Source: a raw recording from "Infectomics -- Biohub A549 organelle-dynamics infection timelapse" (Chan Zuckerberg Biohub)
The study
A collection of live 3D timelapses of A549 human lung adenocarcinoma cells carrying fluorescent reporters, filmed uninfected or after virus infection on Mantis, a combined label-free and light-sheet fluorescence microscope. With this marker there are 9 uninfected fields (well A2) and 45 dengue fields (five wells).

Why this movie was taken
It is one dengue field (MOI 5, well B4) of that collection, not chosen for what it shows, and may be uneventful. Left panel: fluorescence, green = TOMM20 (mitochondria), magenta = pAL40 (viral infection reporter). From general knowledge, not the record, sensors of this kind are anchored in the endoplasmic reticulum and move into the nucleus once the viral protease cuts them. Right panel: label-free phase of the same field, one plane. 67 frames, 30 min apart, from 4 to 37 h after infection, taking the archive's 'hours post perturbation' as the first frame; 0.227 µm per pixel. Frames 34 and 37 are empty (black). Fluorescence is a projection that may not span the cells' whole depth, with gamma 0.7 and fixed contrast; the brightest parts can saturate. Bleaching, drift and focus are uncorrected. Fields of one well can overlap.

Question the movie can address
Do the reporter's location and brightness, the mitochondria, and cell shape or number change over the recording, and if so when and in which cells?

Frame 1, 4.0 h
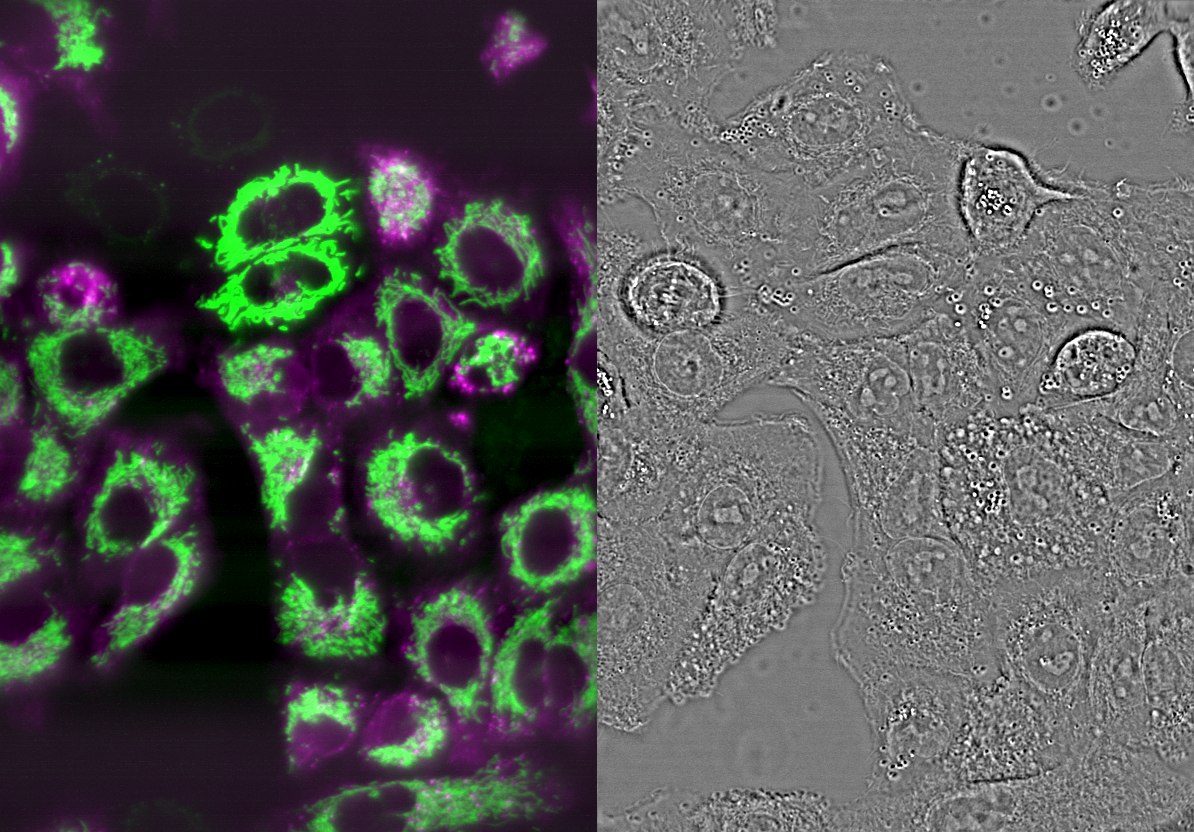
These A549 cells form a patchy epithelial sheet with open gaps. Dengue enters by endocytosis, translates its polyprotein at the endoplasmic reticulum (ER) and builds replication compartments on ER membranes. Its NS2B-NS3 protease cuts the polyprotein and, if pAL40 works like related sensors, would also free the reporter to enter the nucleus. TOMM20, an import receptor on the outer mitochondrial membrane, outlines organelles that supply ATP and host antiviral signalling. In other work, dengue alters mitochondrial fusion and fission, so the movie can test whether reporter relocation accompanies mitochondrial or shape changes.

At 4 h most cells look like an early or pre-replication state. Reporter is weak and mainly cytoplasmic, and most nuclei are darker than their surroundings; the faint haze in a few could be out-of-focus cytoplasm. Mitochondria are short threads and networks, ringing the nucleus or capping one side. Two neighbours carry far more TOMM20, while others visible in phase carry almost none, so expression probably varies between cells. Flat cells show intact nuclei with nucleoli, and some are rich in vesicles or droplets. A few rounded, refractile cells have bright, clumped reporter; they may be dividing, stressed or dying, and thickness adds brightness, so this is not evidence of infection.

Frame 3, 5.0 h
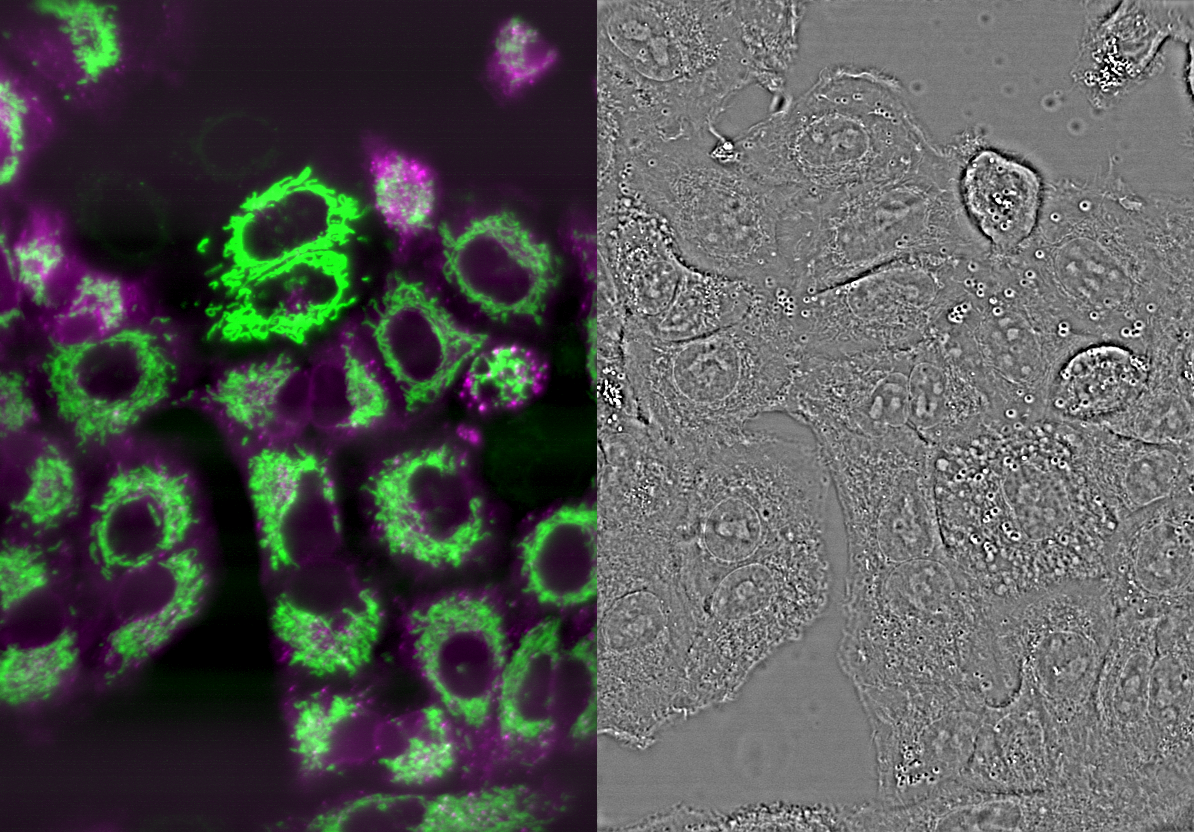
One infected-well cell completes mitosis, and dengue exposure has not visibly stopped cell division here. The rounded cell at the left of the sheet, which had a compact central band in phase at 4 h, has split into two touching daughters by 4.5 h, and both are spreading and flattening at 5 h. That settles one of the earlier ambiguous rounded cells as dividing. TOMM20-labelled mitochondria went to both daughters and now cluster beside the nuclear region. Their reporter stays brighter than in flat neighbours, and some overlaps that region in one daughter; this is probably the thickness of cells still respreading, or reporter redistributed at mitosis, rather than viral cleavage.

The other two rounded cells have not divided. One has retracted its tail and rounded further, while the other keeps its clumped reporter, so stress or detachment remains possible. Elsewhere mitochondria remain threadlike while shifting around the nuclei, and most nuclei still exclude reporter, so protease activity is not yet evident.

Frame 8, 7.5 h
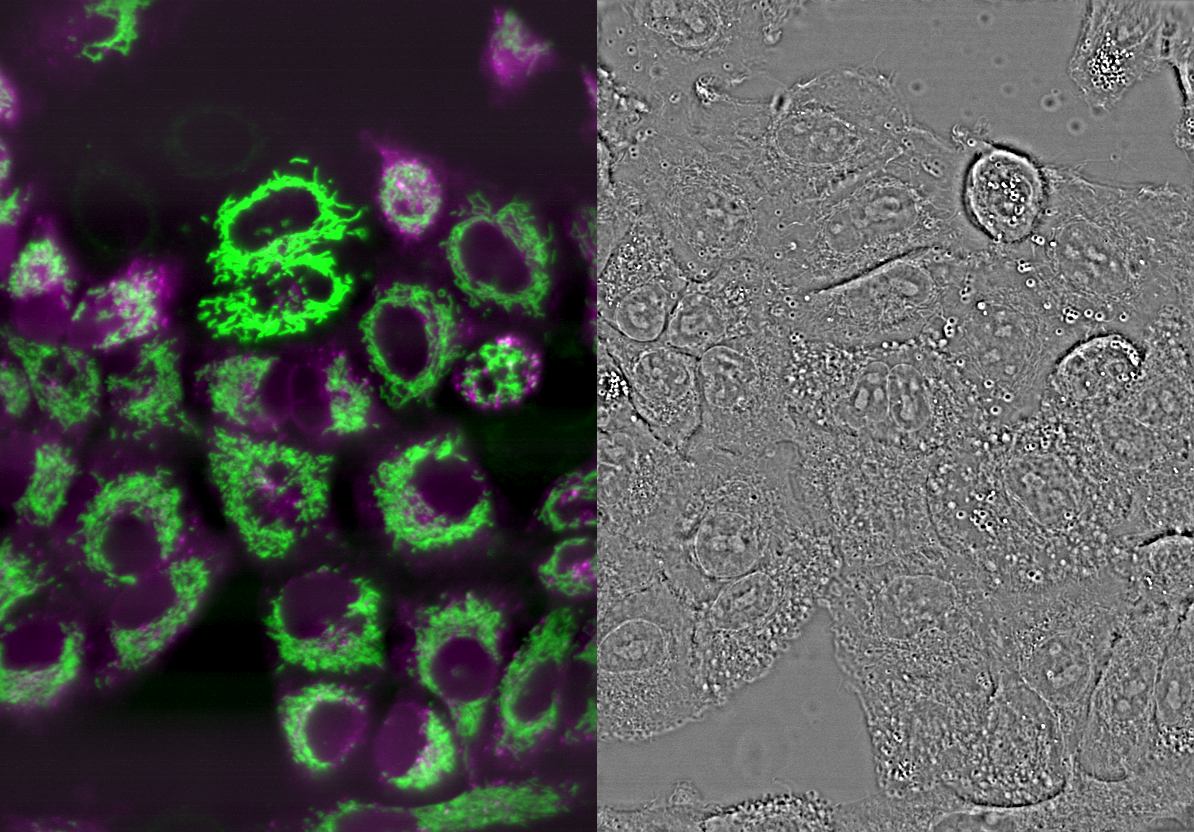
The sheet is still proliferating and closing its gaps, with little sign of viral damage. Just below the earlier daughters, a flat cell rounds up by 6 h, its TOMM20-labelled network breaking into short pieces spread through the cytoplasm. By 6.5 h it is two daughters, which have flattened by 7.5 h with threads regrowing. In other cells, mitotic CDK1 activates Drp1 to fragment mitochondria so that both daughters inherit them, which fits this fast, reversible change better than infection does. A cell at the right edge rounds by 7 h and also appears to split.

The two cell groups meanwhile spread into the cleft between them, probably by lamellipodial crawling. They seal its narrow upper arm over roughly 50 µm, but the wide wedge below stays open, and about three quarters of the starting free area remains.

The two persistently rounded cells still have not divided, making mitosis unlikely; one holds coarse mitochondrial clumps and bright reporter puncta, suggesting stress or death. Several nuclei carry faint reporter haze, as before, but none shows a clear, sustained rise, so protease cleavage remains unproven.

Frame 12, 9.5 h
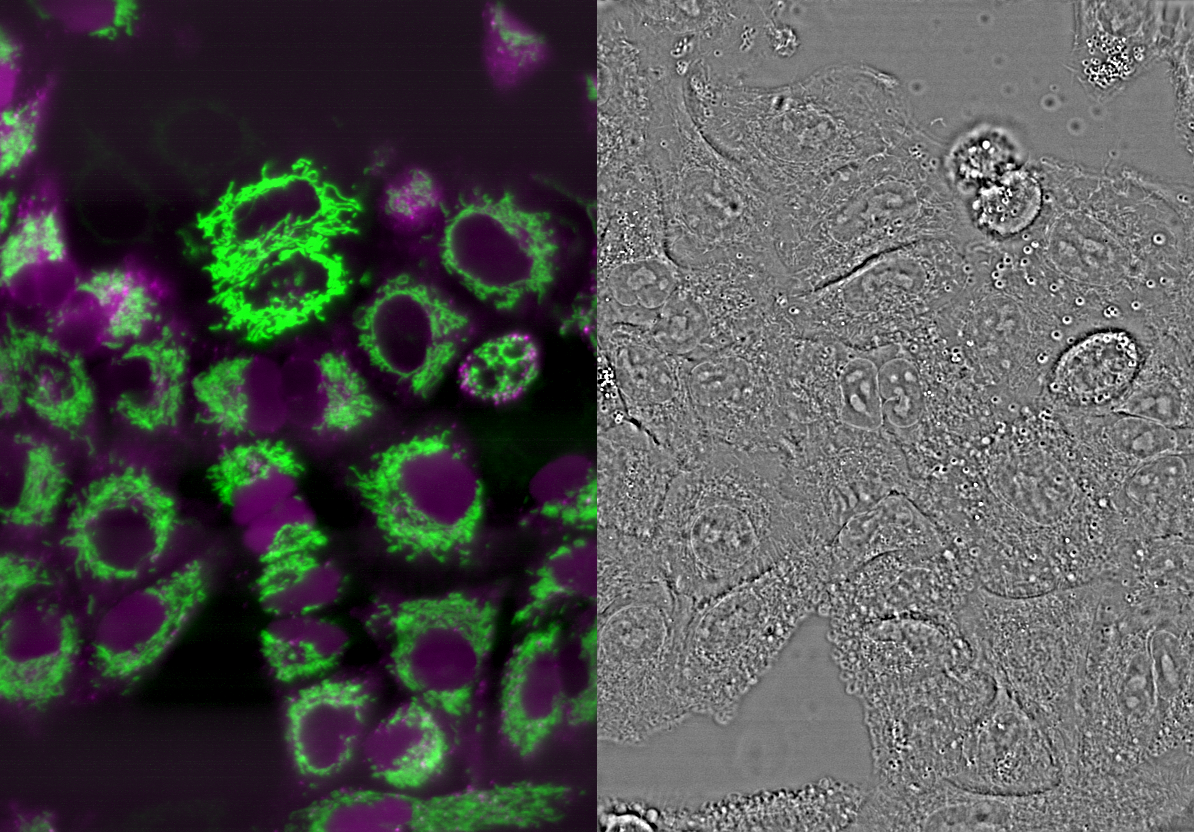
The sheet keeps proliferating, and reporter now accumulates in some nuclei. The central cell with no clear nuclear void at 7.5 h has divided by 8 h; the cell below rounds by 8.5 h and splits by 9 h. Both daughter pairs are flattening at 9.5 h, their TOMM20-labelled mitochondria extending again beside the nuclei.

The daughters' nuclei fill with reporter soon after division, and the right-edge daughters' nuclei are bright too. Several cells not seen dividing, including one right of the new daughters, show a smaller rise, while two ring-shaped neighbours stay dark. Early protease cleavage is the better explanation: in three uninfected fields nuclei stay dark, even in cells that divide, and an ER-anchored sensor of this design starts to enter dengue-infected U2OS nuclei about 8 h after infection but not mock ones (PMC9640912). Soluble reporter entering as nuclei reform after mitosis would not explain the non-dividing cells. Infection is therefore likely in the filling cells, though no viral marker shows it directly.

My earlier doubt about mitosis in the upper rounded cell now looks wrong: it partly respread, rounded fully at 9 h and is now two-lobed, probably in cytokinesis, though death by fragmentation remains possible. The other rounded cell keeps its clumped mitochondria.

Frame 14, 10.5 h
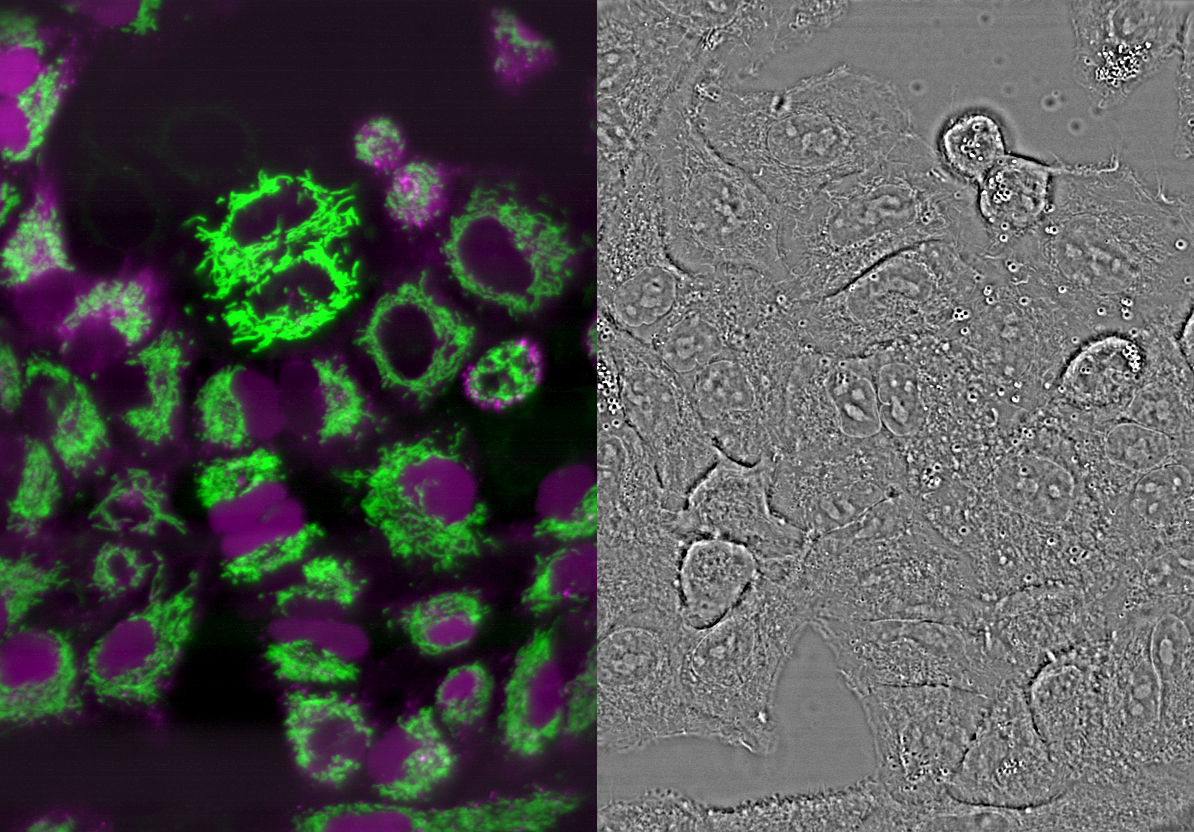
Reporter now seems to follow a cell's prior state rather than division itself. The lower-right cell already had a reporter-filled nucleus at 9.5 h; by 10 h it had rounded, with the reporter dispersed and its mitochondria broken into short pieces, and by 10.5 h two daughters had compact, bright nuclei. Nuclear envelope breakdown probably released a soluble pool that the daughters re-imported. The left-central cell, whose nucleus was dimmer, contracted and probably divided over the same hour, yet its daughters' nuclei are not filled with reporter, though they may still be reassembling. This weakens mitosis alone as the cause of the nuclear signal and favours a pre-existing cleaved pool, without proving infection.

The earlier daughters and the large right-central cell keep nuclear reporter, while the ring-shaped neighbours stay dark. The upper two-lobed cell has separated into two bodies, and the lower one is re-extending a thin process, which supports cytokinesis over fragmentation. The other rounded cell keeps its coarse mitochondrial clumps and peripheral reporter.

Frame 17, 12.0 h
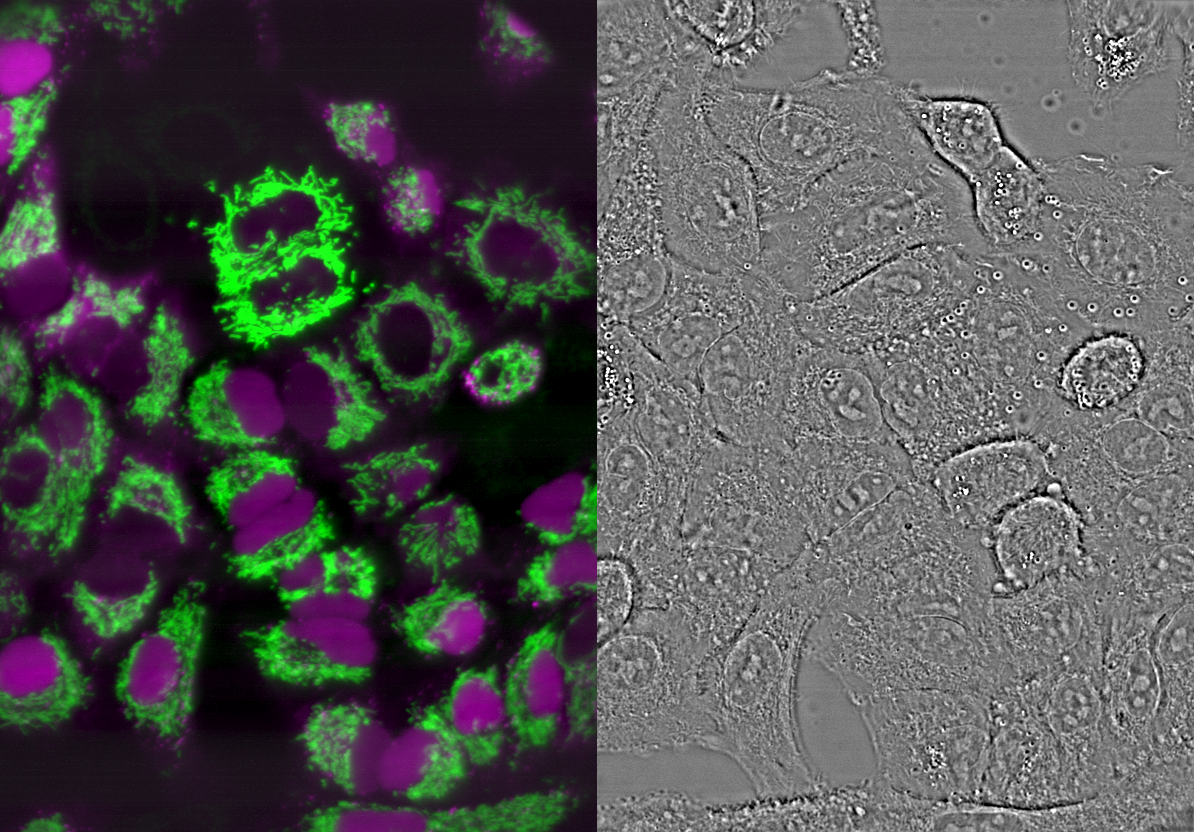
The infected-well sheet is still dividing, and one division gives a cleaner test of where nuclear reporter comes from. The large right-central cell, whose nucleus was filled with reporter through 11 h, has rounded by 11.5 h. Its nuclear signal disperses as the envelope presumably breaks down, and its TOMM20-labelled network scatters into short pieces. By 12 h it is two daughters, one still rounded with cortical blebs common in late cytokinesis. Their nuclei are not yet clearly refilled, so re-import remains to be seen.

The left-central daughters, born around 10.5 h, have flattened with mitochondria capping opposite sides, yet their nuclei remain dim. Incomplete reassembly now looks less likely, strengthening the link to a pre-existing pool. That fits protease cleavage in some cells, but varying reporter expression could also contribute.

The upper pair is spreading, and each now concentrates reporter in a compact, probably nuclear region, further supporting cytokinesis over fragmentation. The ring-shaped neighbours stay dark, and the persistently rounded cell keeps its clumped mitochondria.

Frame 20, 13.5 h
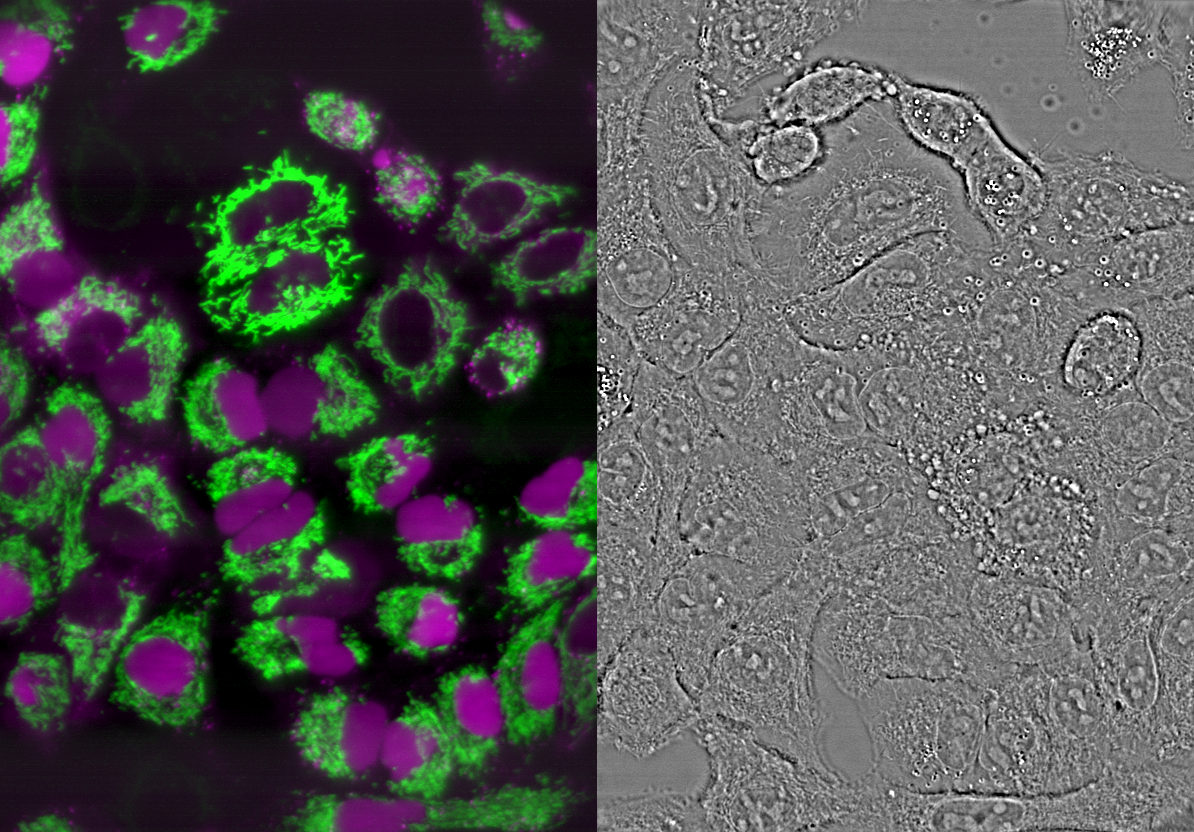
Dividing cells now pass on the reporter state they had before mitosis, and there are examples both ways. The right-central daughters had refilled their nuclei with reporter by 12.5 h and keep it as they flatten, which completes the re-import left open at 12 h. The upper-right ring-shaped cell, whose nucleus excluded reporter, rounds fully on retraction fibres by 13 h, and by 13.5 h it is two flattening daughters with dark nuclei and regrowing TOMM20-labelled threads. Envelope breakdown alone therefore does not load nuclei; a soluble, possibly protease-cleaved, pool probably has to exist first.

That pool also leaks from one nucleus without mitosis. In the lower-central stack, a daughter born around 9 h with a lobed nucleus and small satellite lobes loses about half its nuclear reporter at 13.5 h, and a haze fills the cell around the emptied main lobe while its mitochondria stay in place. Rupture of the nuclear envelope is the likely cause, since the cell never rounds.

Infection remains plausible but unproven; dark cells could be uninfected, earlier in infection or low in reporter.

A cell with almost no TOMM20 at the upper free edge also rounds and splits, so proliferation continues. The persistently rounded cell stays clumped, and the other ring-shaped cell stays dark and undivided.

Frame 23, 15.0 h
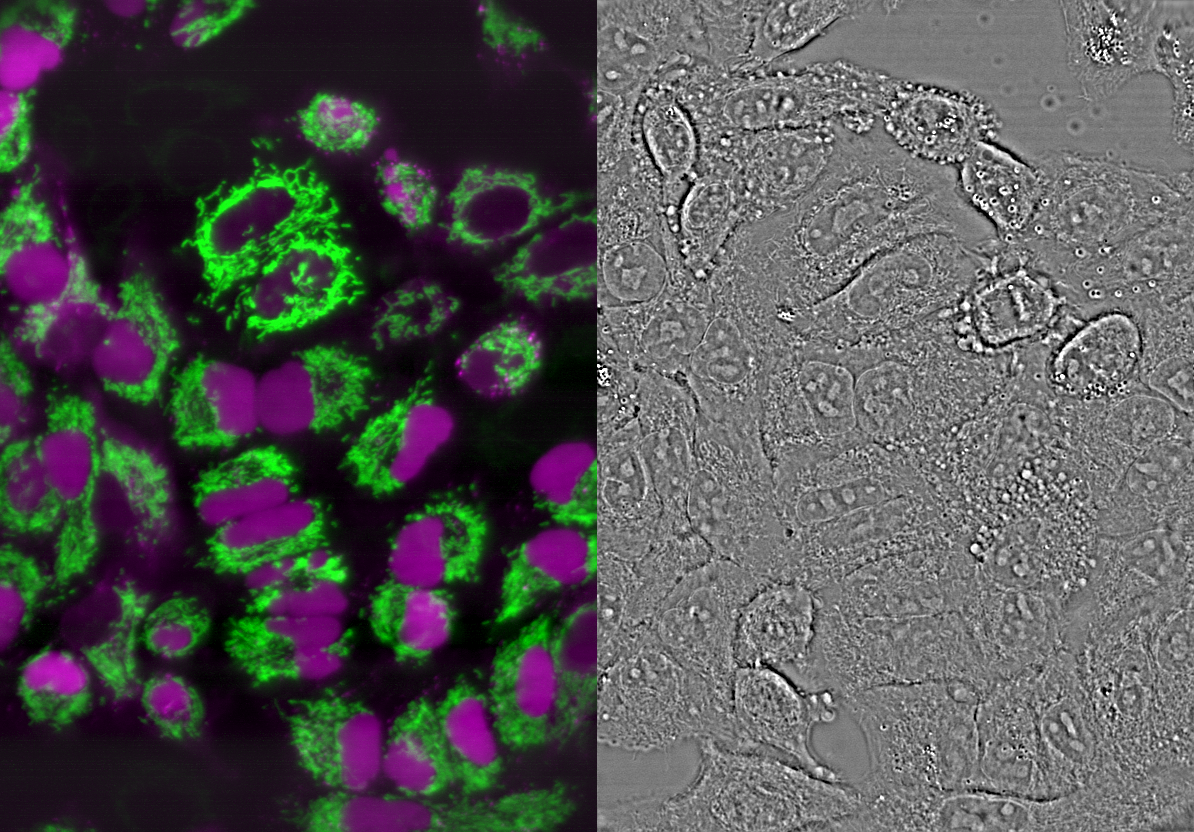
Reporter is accumulating in nuclei without mitosis, alongside continued division. Two left-side cells that stay flat gain nuclear signal from 13.5 to 15 h, and a central cell beside the established bright daughters also fills its nucleus more evenly. Envelope breakdown cannot explain these gradual rises; progressive protease cleavage is a good candidate, although rising reporter expression is possible. Another left-side pair, with mitochondria capping opposite sides, remains dim, so cells are not changing in step.

The lower-left cell with a filled nucleus rounds on retraction fibres by 14.5 h, dispersing its reporter; by 15 h both daughters hold it in compact nuclei, so re-import takes less than about 30 min here. The remaining ring-shaped cell, still dark at 14.5 h, has now entered mitosis: phase shows a probable metaphase plate, and its TOMM20 network is dim and broken, partly perhaps because rounding shifts its depth. A low-TOMM20 cell near the upper edge also divides. The persistently rounded cell remains clumped.

